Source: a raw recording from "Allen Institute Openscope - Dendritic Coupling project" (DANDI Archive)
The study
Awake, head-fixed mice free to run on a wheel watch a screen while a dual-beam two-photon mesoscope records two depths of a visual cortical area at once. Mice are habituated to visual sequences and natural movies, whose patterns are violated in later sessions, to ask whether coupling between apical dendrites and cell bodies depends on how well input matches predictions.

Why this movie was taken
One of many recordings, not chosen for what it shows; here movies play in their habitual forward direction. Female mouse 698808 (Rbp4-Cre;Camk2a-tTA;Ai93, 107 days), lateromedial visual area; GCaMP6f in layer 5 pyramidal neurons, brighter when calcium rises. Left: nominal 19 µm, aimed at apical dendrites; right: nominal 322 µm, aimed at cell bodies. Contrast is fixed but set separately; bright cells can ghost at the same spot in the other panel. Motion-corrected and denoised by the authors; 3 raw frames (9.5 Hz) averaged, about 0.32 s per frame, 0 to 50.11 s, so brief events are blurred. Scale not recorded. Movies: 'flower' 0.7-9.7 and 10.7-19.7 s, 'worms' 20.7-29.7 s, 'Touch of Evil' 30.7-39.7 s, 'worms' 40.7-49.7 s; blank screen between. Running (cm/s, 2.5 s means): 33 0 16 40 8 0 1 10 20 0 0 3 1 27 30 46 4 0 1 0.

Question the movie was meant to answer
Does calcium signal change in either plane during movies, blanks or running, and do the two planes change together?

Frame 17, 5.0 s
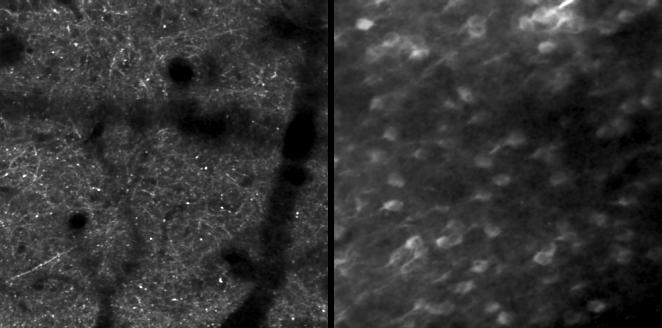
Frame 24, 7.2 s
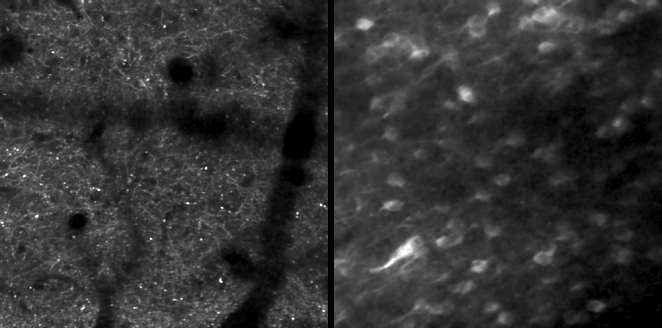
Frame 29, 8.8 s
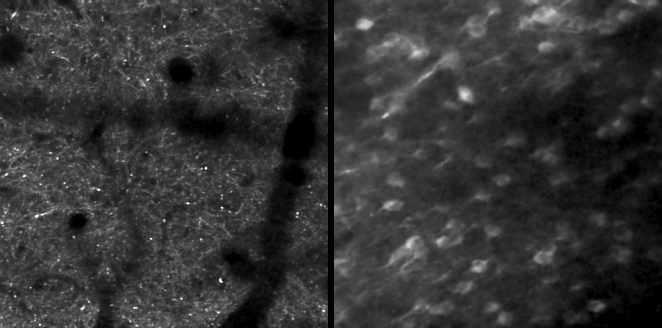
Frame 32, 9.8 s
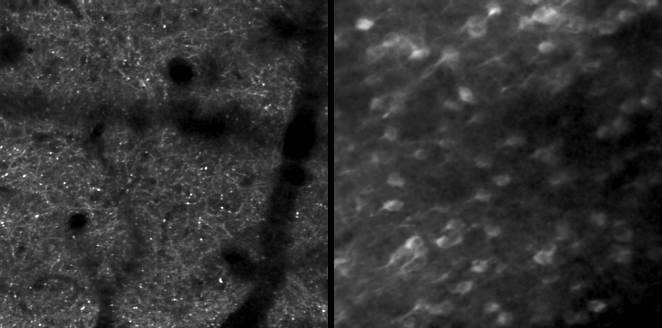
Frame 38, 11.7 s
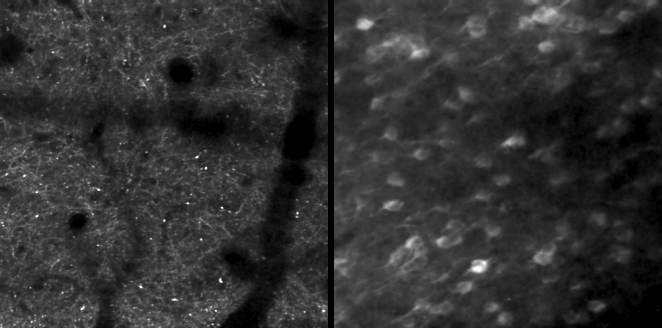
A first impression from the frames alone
Deep processes nearly all lean the same way, so tufts may sit sideways from their somata. Seen: processes that fill with calcium at 5.0, 7.2, 8.8, 23.6, 36.6, 40.7 and 45.1 s all run in roughly the same slanting direction. The thick process at the field's edge has the same slant and its soma is out of view, while its candidate branches lie inside the field. The soma at the opposite edge also has its candidate segments displaced inward, toward the side where the processes lean. Known: cortex curves laterally, so apical dendrites can tilt relative to a vertical optical axis. Inference: one consistent lateral offset could link somata to tufts, and would explain why many somatic bursts have no tuft flash in the field. This is not explained in the notes.

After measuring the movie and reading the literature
Deep branches slant; one treetop may sit sideways
In one patch of one mouse's visual cortex, the clearest branches leaving active deep neurons slant the same way, and one slanting trunk flashed in all three of its events together with surface branches about 180 pixels further along that slant, which suggests, without proving, that this neuron's treetop lies well to the side of its trunk.

The decisive tests are missing: there is no z-stack and no tracing, so I cannot see whether the slanting processes rise to the surface. The test that could be run, a preferred displacement between planes over all cells, found none along the slant, though injected tufts show that it misses sparse or large offsets.

What is seen. A layer 5 pyramidal cell's apical dendrite would appear as a dot if it rose along the optical axis. Instead, active somata here show processes tens of pixels long. All 9 that I traced by eye point to 188-220 degrees. Without choosing by eye, 14 of 26 lie at 180-240 in this movie, 23 of 32 at 86 days and 10 of 26 at 112 days. One-sidedness passes two tests in the other two sessions, but only one in this movie, and fails a third throughout. The sessions share most cells: one field, one animal. No other mouse is significant (0 of 3), though one shows a weak similar tendency.

One trunk at the top edge is the best case. In 3 of 3 events, seven superficial segments flash with it; over all deep pixels it is their best match (r=0.90, shifted-time maximum 0.70), also in grouping done without reference to it. They lie 181 pixels away at 206 degrees. Three weeks earlier the link recurs only partly: correlations sit at or under the null maximum, and the aligned maps rest on one or two branches. Across this mouse, 3 deep structures link to displaced branches; 2 follow the slant, 1 does not. The field's shape alone gives 12-17% chance agreement for those two. The reader's right-edge soma is not confirmed in this movie.

Could processing do it? Averaging three frames hides lags under about 0.3 s and could merge separate cells' events; 50 s gives only three events; maximum projection and choosing favour in-plane processes. Denoising and averaging would not be expected to place branches 180 pixels away, and crosstalk sits at zero displacement. Motion smear would be two-sided.

Oblique apical dendrites, about 65% likely, explain this best. Cause and size are untested: 0.2 mm and 35 degrees assume a 400 micrometre field, and local runs suggest steeper tilt. Whether the offset explains silent tufts was not tested.

The nearest paper opened, PMC13537764, notes that brain curvature or coverslip angle left only one compartment visible in three mice. Oblique dendrites are ordinary anatomy; what is left is a measured slant and one to two offsets in one LM field, and a reason to check for lateral offset before reading tuft silence as decoupling.

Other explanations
1. Basal dendrites, obliques or axons caught in plane (about 20%). For: secondary cluster at 0-60 deg and failed polarity test in the main movie. Against: one-sidedness in the two other sessions and the edge trunk's displaced branches. Deciding test: z-stack, not available.
2. Motion or scan smear (about 3% for the long thin processes): would be symmetric and affect all cells. May explain the roughly horizontal elongation in other mice (axis 12-17 deg, significant in 1 of 3).
3. Crosstalk: real, at zero displacement (Z 7.8-22.6 in four movies); cannot place branches about 180 px away. It likely explains three strong groups in mouse 621603 whose best deep site is 7-11 px from a segment.
4. Co-firing of different neurons (about 25% for the edge trunk): timing is resolved only to about 0.3 s and rests on 3 events; continuity between trunk and branches is not traced.
5. Field geometry: a point placed at random in the field falls within 10 deg of 209 with chance 12% (edge trunk) or 17% (right-edge soma); the field edge also biases any branch centre inward.
6. Bursts that fail to reach the tuft, versus tufts out of field: not separated.

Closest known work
Nearest opened: PMC13537764 (passages): in frontal cortex, brain curvature or coverslip angle meant that in three mice only one compartment, soma or dendrite, could be imaged. Same: geometry separates where soma and tuft can be imaged. Differs: other area, not simultaneous, no direction or offset measured. Left as new: only the measured common slant in one LM field and one to two trunk-to-branch offsets.
PMC10192216 (passages): window gently compresses the brain, making L5 somata shallower; no lateral offset in passages read.
PMC10860604 (passages): somata and dendrites not from the same neurons; calls for simultaneous multiplane imaging; no geometry in passages read.
PMC6974354 (passages): V1 L5 neurons followed from soma along trunk to tuft with z-stacks, the method that would settle this.
PMC4951199 (passages): mesoscope axial resolution 4.09 um.
PMC6727359, PMC12321573: not opened, leads only. Oblique apical dendrites where cortex curves are established knowledge, not checked in a paper here.

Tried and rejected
Against or null:
- Population correlogram: main peak at zero (crosstalk). Coarse smoothing at 86 d peaked at (108,-16), p=0.047, i.e. rightward, opposite to the slant; with the centre excluded it was not significant (3.4 vs 3.9), nor were main (3.1 vs 3.8) or 112 d (3.2 vs 3.9). Power: injected tufts were found in about the right place at 80 px (all or half of cells) and 140 px (all), not at one quarter of cells or at 220 px, so a sparse or large offset is not excluded.
- Polarity dipole: p 0.18-0.93 in this mouse; free-angle p=0.31 in the main movie.
- Groups: 22 across five movies (4, 7, 1, 10, 0); 4 passed, all in mouse 698808 (2 clearly, 2 marginal), one at 67 deg; 8 of 12 groups in this mouse did not pass.
- Edge ROI at (222,12): 0.56 vs null max 0.55; it included another soma, which fires alone at f60; moved to the trunk itself in checks.
- Process widths are 3-5 px in 3 of 5 measured; f29 and f144 are broader, up to 12.75 px.
- Nominal depths as a z-stack: rejected, deep views nearly the same.
- 112 d: trunk silent, no linked segments.
- Not run: z-stack tilt, tracing, whole-session correlations, cell-by-cell test of missing tuft flashes (data not available).

